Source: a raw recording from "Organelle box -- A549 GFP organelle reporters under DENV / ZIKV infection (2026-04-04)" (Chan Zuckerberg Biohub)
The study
Live human lung adenocarcinoma cells (A549), each well carrying one GFP-tagged organelle marker, were imaged in 3D every 6 h on a spinning-disk confocal under three conditions, one well each: uninfected, dengue virus or Zika virus.

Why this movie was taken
It is one of 9 fields from dengue well A5 with the PNPLA2 marker, part of a systematic collection and not chosen for any event. Companion movies show Zika (A6) and uninfected (A4) wells with the same fixed contrast. Left panel: GFP-tagged PNPLA2, listed as a lipid-droplet marker, as a maximum projection that may not span the whole cell depth (gamma 0.7; brightest parts can saturate). Right panel: label-free phase of the same field, one plane. No channel reports which cells are infected. Five frames, at 0, 6, 12, 18 and 24 h after the first; filming began a few hours after virus was added, exact delay and dose not given. 0.352 µm per pixel. Cells can move, divide or detach unseen between frames. Bleaching, drift and focus are uncorrected; fields may overlap and are not independent replicates.

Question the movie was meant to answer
Do the distribution or brightness of the PNPLA2 reporter, and the shape, number or arrangement of the cells, change over 24 h in the dengue-exposed well, and if so how?

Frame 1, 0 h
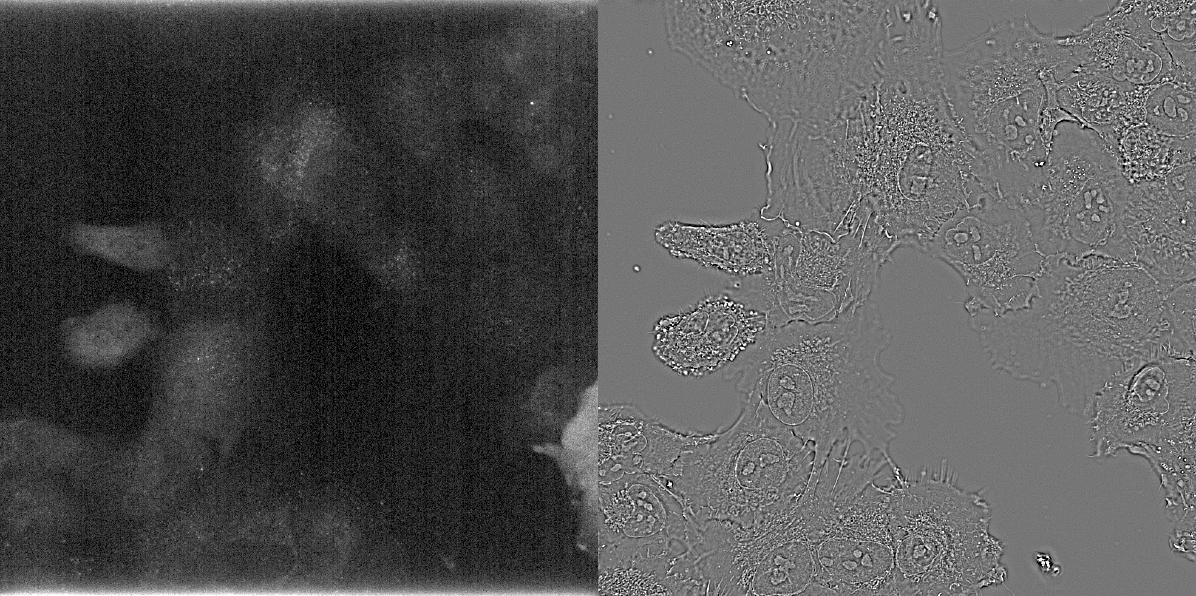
These A549 cells are lung-derived epithelial cells carrying GFP-tagged PNPLA2 (ATGL), the lipase that starts triglyceride breakdown at the lipid droplet surface. Known work places PNPLA2 partly in the cytosol and ER and partly on droplets, depending on cofactors and on how much fat is stored. Dengue replicates on remodelled ER membranes; in other cell systems its capsid protein binds droplets, and infection can drive droplet breakdown to fuel replication. The experiment asks whether the reporter and the cells change as exposure lengthens.

At this point, a few hours after virus was added, most cells look healthy: they lie flat in a loose, incomplete sheet, with distinct nuclei and nucleoli, granular cytoplasm around the nucleus, and thin lamellae reaching into open gaps. Two cells at one margin are more compact and densely granular; their stronger haze may simply reflect thickness, and nothing shows that they are infected. PNPLA2 is mostly faint and diffuse, with fine puncta near the nuclei of a few cells, plausibly small droplets. One cell at the field edge is far brighter, with signal filling its body and a protrusion, so reporter level evidently varies between cells. Brightness therefore has to be followed cell by cell, against this early, already exposed baseline.

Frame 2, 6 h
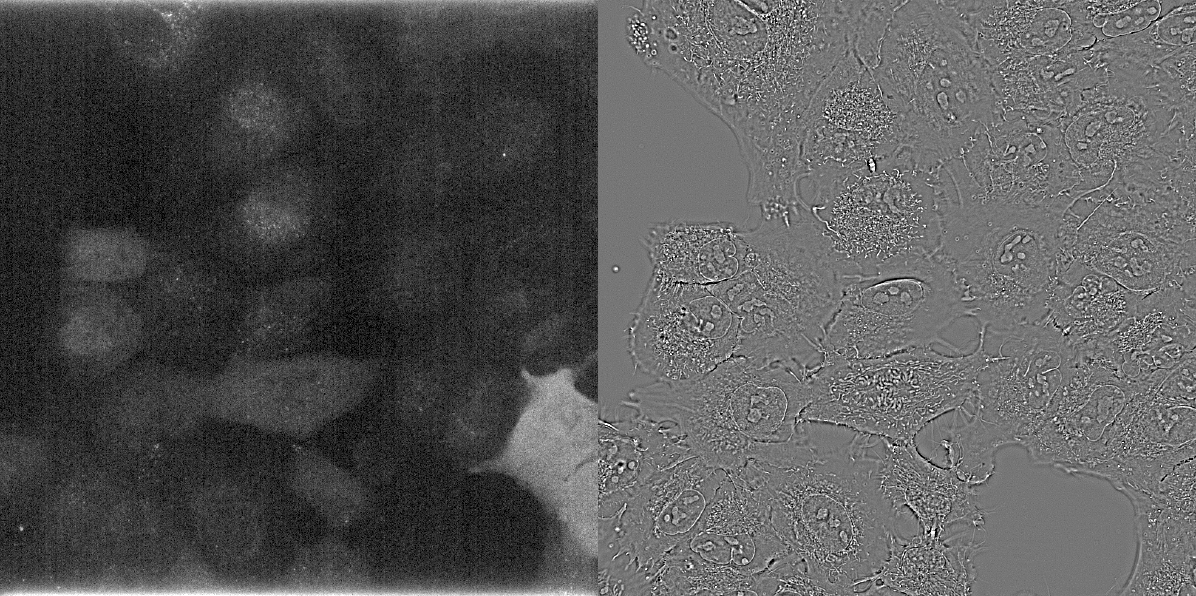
The cells are closing the sheet: over 6 h they have migrated and spread into the central gap, leaving a smaller opening there, while the open edge beside the two compact cells has also narrowed but persists. Cell-free area falls from about 28% to 12% of the field. This is ordinary A549 motility, and no cell is clearly dying. The two compact margin cells now lie against each other behind a thin shared front, with nuclei visible, so their earlier density was at least partly a matter of shape rather than lasting damage.

PNPLA2 still differs mainly between cells. The very bright cell has spread or moved further into view beside the gap, extending pointed protrusions. Its reporter fills the cytoplasm almost evenly, suggesting a high-expressing cell whose lipase is largely off droplets; a dark seam may mark a second bright cell. A moderately bright, mostly diffuse cell now bridges the former gap, probably by migration. Two granular neighbours carry perinuclear puncta where one punctate cell stood earlier. Their organelles are gathered at the outer ends, their nuclei face each other, and a small refractile body like a midbody remnant lies between them, so they are probably daughters of an unseen division. None of this yet points to dengue, and a field-wide PNPLA2 change is not evident.

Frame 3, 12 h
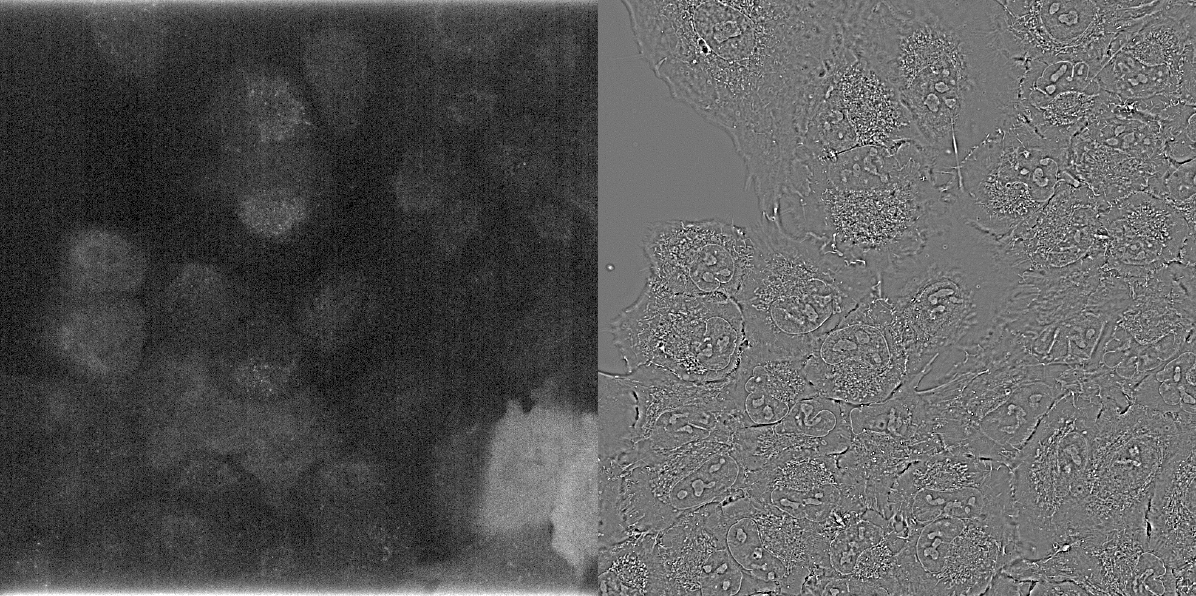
The sheet is still filling in. Cells have moved or spread across the remaining lower gap and closed it, while the opening along the upper margin persists; about 7% of the field is still bare. More nuclei now lie close together in the lower half, consistent with unseen divisions as well as immigration. The cells keep clear nuclei and nucleoli, and none is visibly rounding up or dying, so exposure has not halted spreading here.

The very bright cell has exchanged its pointed protrusions for a broad, blunt front where the gap was. A sharp step in PNPLA2 signal now supports a second high expresser overlapping or abutting it. Both remain diffuse, with no visible shift of the reporter onto droplets. A moderately bright, diffuse area of about the same intensity as the former bridging cell now lies at and just below its site and appears to cover more than one nucleus, so that cell has probably stayed and spread, divided or been joined by similar cells.

The two granular neighbours keep their puncta toward their outer ends with nuclei between, and now touch along a thin contact line, as sisters might. Their persistence gives no sign of rapid droplet loss, though infection in these cells is unknown.

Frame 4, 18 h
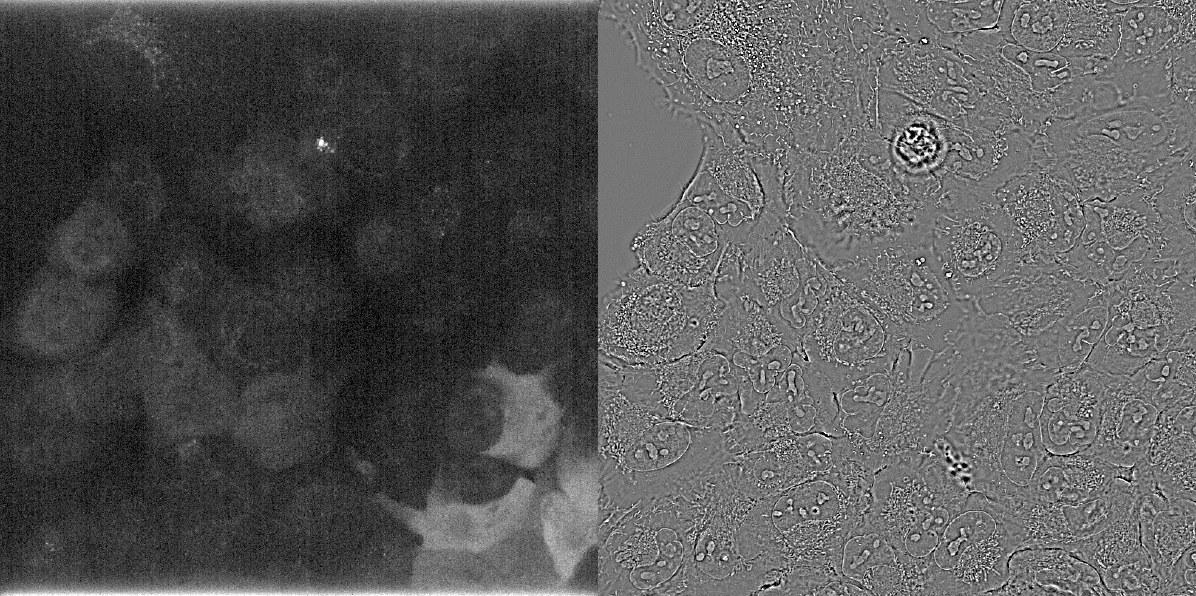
The sheet has nearly closed, with only part of the upper opening left, about 4% of the field, and the first likely death appears. One cell or cell remnant, about 13 µm across, is compact, round and coarsely granular, with a small intense PNPLA2 clump at the same place. This looks more like a dying cell than mitosis, but it may be debris lying on the sheet, and its signal could be autofluorescence or trapped reporter. A second, smaller granular body with weaker signal lies near the high expressers and also looks like debris. Such bodies among mostly intact cells cannot be attributed to dengue.

The bright group now includes at least three high expressers: one curves around a dim neighbour, one extends pointed processes, and another lies at the edge. Division, immigration or separation of overlapping cells could explain this. Their PNPLA2 remains diffuse.

Of the paired punctate cells, a granular cell close to the lower sister's site is probably that cell, with weaker, more diffuse signal. The other is no longer recognisable; the round body lies near its former place, so it could be its remnant, but that is a guess. Puncta are clearer in a cell at the upper margin. Uncertain identity and focus prevent reading this as droplet loss or transfer of lipase between compartments.

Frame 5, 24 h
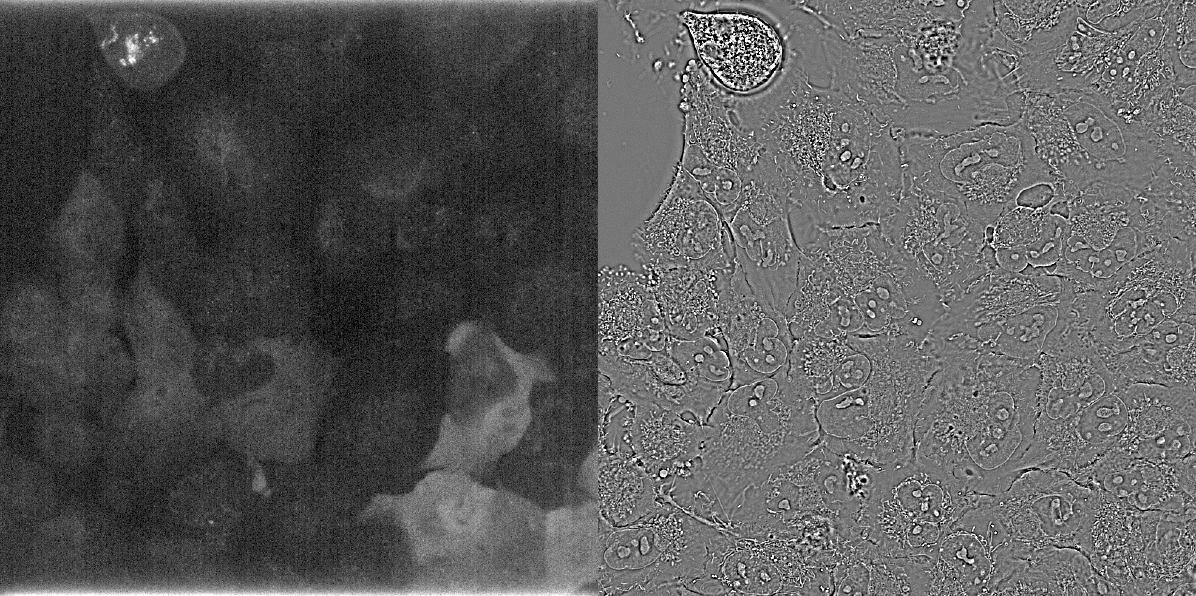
The clearest event is at the remaining gap, where a cell has pulled in its spread edges and become a swollen, densely granular teardrop about 30 µm across, with fragments left on the bare surface beside it. It is probably the cell with distinct PNPLA2 puncta there at 18 h. It now holds intense clumps in a diffuse haze. Rounding would crowd droplets together and thicken the light path, so the clumps need not mean new recruitment of lipase; autofluorescence is also possible. Early death or detachment seems likelier than mitosis, since no chromosome plate is evident, but dengue cannot be assigned.

The round body seen at 18 h has left its place; a weakly fluorescent granular body nearer the upper edge may be its remnant. Another granular fragment in the lower sheet also carries signal, brighter than the small one seen at 18 h. One cell away from the gap is now bordered by a few smooth, clear spaces, the largest about 13 µm long, with no PNPLA2 signal on them; they could be swollen vacuoles or slits between cells. Elsewhere the cells remain flat and crowded, with clear nuclei. The high expressers have reshaped, one almost encircling a dim neighbour, and the brightest parts of the group are about a quarter dimmer, yet their PNPLA2 stays diffuse. Over 24 h, cell arrangement changed more than reporter distribution; judging a dengue effect requires the companion wells.

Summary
PNPLA2 (ATGL) starts triglyceride breakdown at the lipid droplet surface and, in other work, moves between cytosol or ER and droplets. Here, A549 cells exposed to dengue mainly spread, crowded together and closed their sheet. At 0 h they formed a loose sheet with a wide central gap. By 6 h cells had migrated into it, and by 12 h it was filled, with closely spaced nuclei suggesting unseen divisions; one granular pair at 6 h, with a midbody-like remnant between, was probably a recent division. Bare area fell from about 28% to 12, 7, 4 and 3% of the field, leaving only a margin opening.

The reporter differed mainly between cells: faint in most, punctate near some nuclei, and strong but diffuse in a few. One very bright cell at 0 h became possibly two by 6 h and at least three by 18 h, by division, immigration or separation of overlapping cells. A round, granular body with a fluorescent clump appeared at 18 h. At 24 h a cell beside the gap had retracted and swollen, with intense internal clumps, and is probably dying. Most other cells stayed flat with clear nuclei.

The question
Partly answered. Cell arrangement clearly changed: the central gap closed between 0 and 12 h, crowding increased through 24 h, and rounded, probably dying cells or remnants appeared at 18 and 24 h. PNPLA2 showed no consistent field-wide shift in distribution. Typical cell signal rose slightly as the sheet filled, no more than in the uninfected fields. Puncta came and went in individual cells, but identities were mostly lost over 6 h intervals. Intense clumps appeared only in the rounded bodies, while high expressers stayed diffuse throughout.

Two uninfected companion fields behave much the same: their gaps shrink (26 to 0% and 56 to 12% bare), their high expressers are diffuse, and one holds very bright debris already at 0 h. So closure, diffuse reporter and fluorescent debris are not evidence of dengue. Deaths are too few to compare, infected cells are unmarked, and baseline was already post-exposure, so no dengue effect on PNPLA2 is shown.

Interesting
1. High expressers stay diffuse while some dim cells show puncta, with or without virus. Excess lipase may exceed droplet binding sites or cofactors, strong haze may hide puncta, or the lipase may have consumed its own droplets: in hepatoma cells, ATGL expressed with its activator ABHD5 degrades most droplets and much of it turns diffuse [PMC7316345]. The pattern is clear, the cause uncertain. Oleate loading, a lipid dye and a catalytically dead reporter would test it.

2. The bright group covers more of the field with time, and its brightest parts hold steady to 18 h, then dim by about a quarter at 24 h. One uninfected field dims similarly and another does not, so dengue is not needed; dilution by division, bleaching, thinning or different cells in view could explain it. Low confidence. Imaging every 10–20 min with a nuclear marker and integrated signal per cell would separate these.

3. High expressers curve around dim neighbours at 18 and 24 h, and a moderately bright cell does so at 24 h. An uninfected field shows the same outline, so crowding and overlap are likeliest; engulfment is weakly supported. Full z-stacks with a membrane dye would decide.

4. A few smooth, clear spaces border one cell at 24 h. Two other dengue fields and one Zika field show cells ringed by honeycomb-like clear vacuoles at 24 h, and the two uninfected fields examined do not. Zika can cause ER-derived vacuoles in other cell types [PMC9555206], but here the spaces may be gaps between cells, and this is too few fields to claim an effect. Viral-antigen, ER and caspase staining, with counts over all fields, would test it.

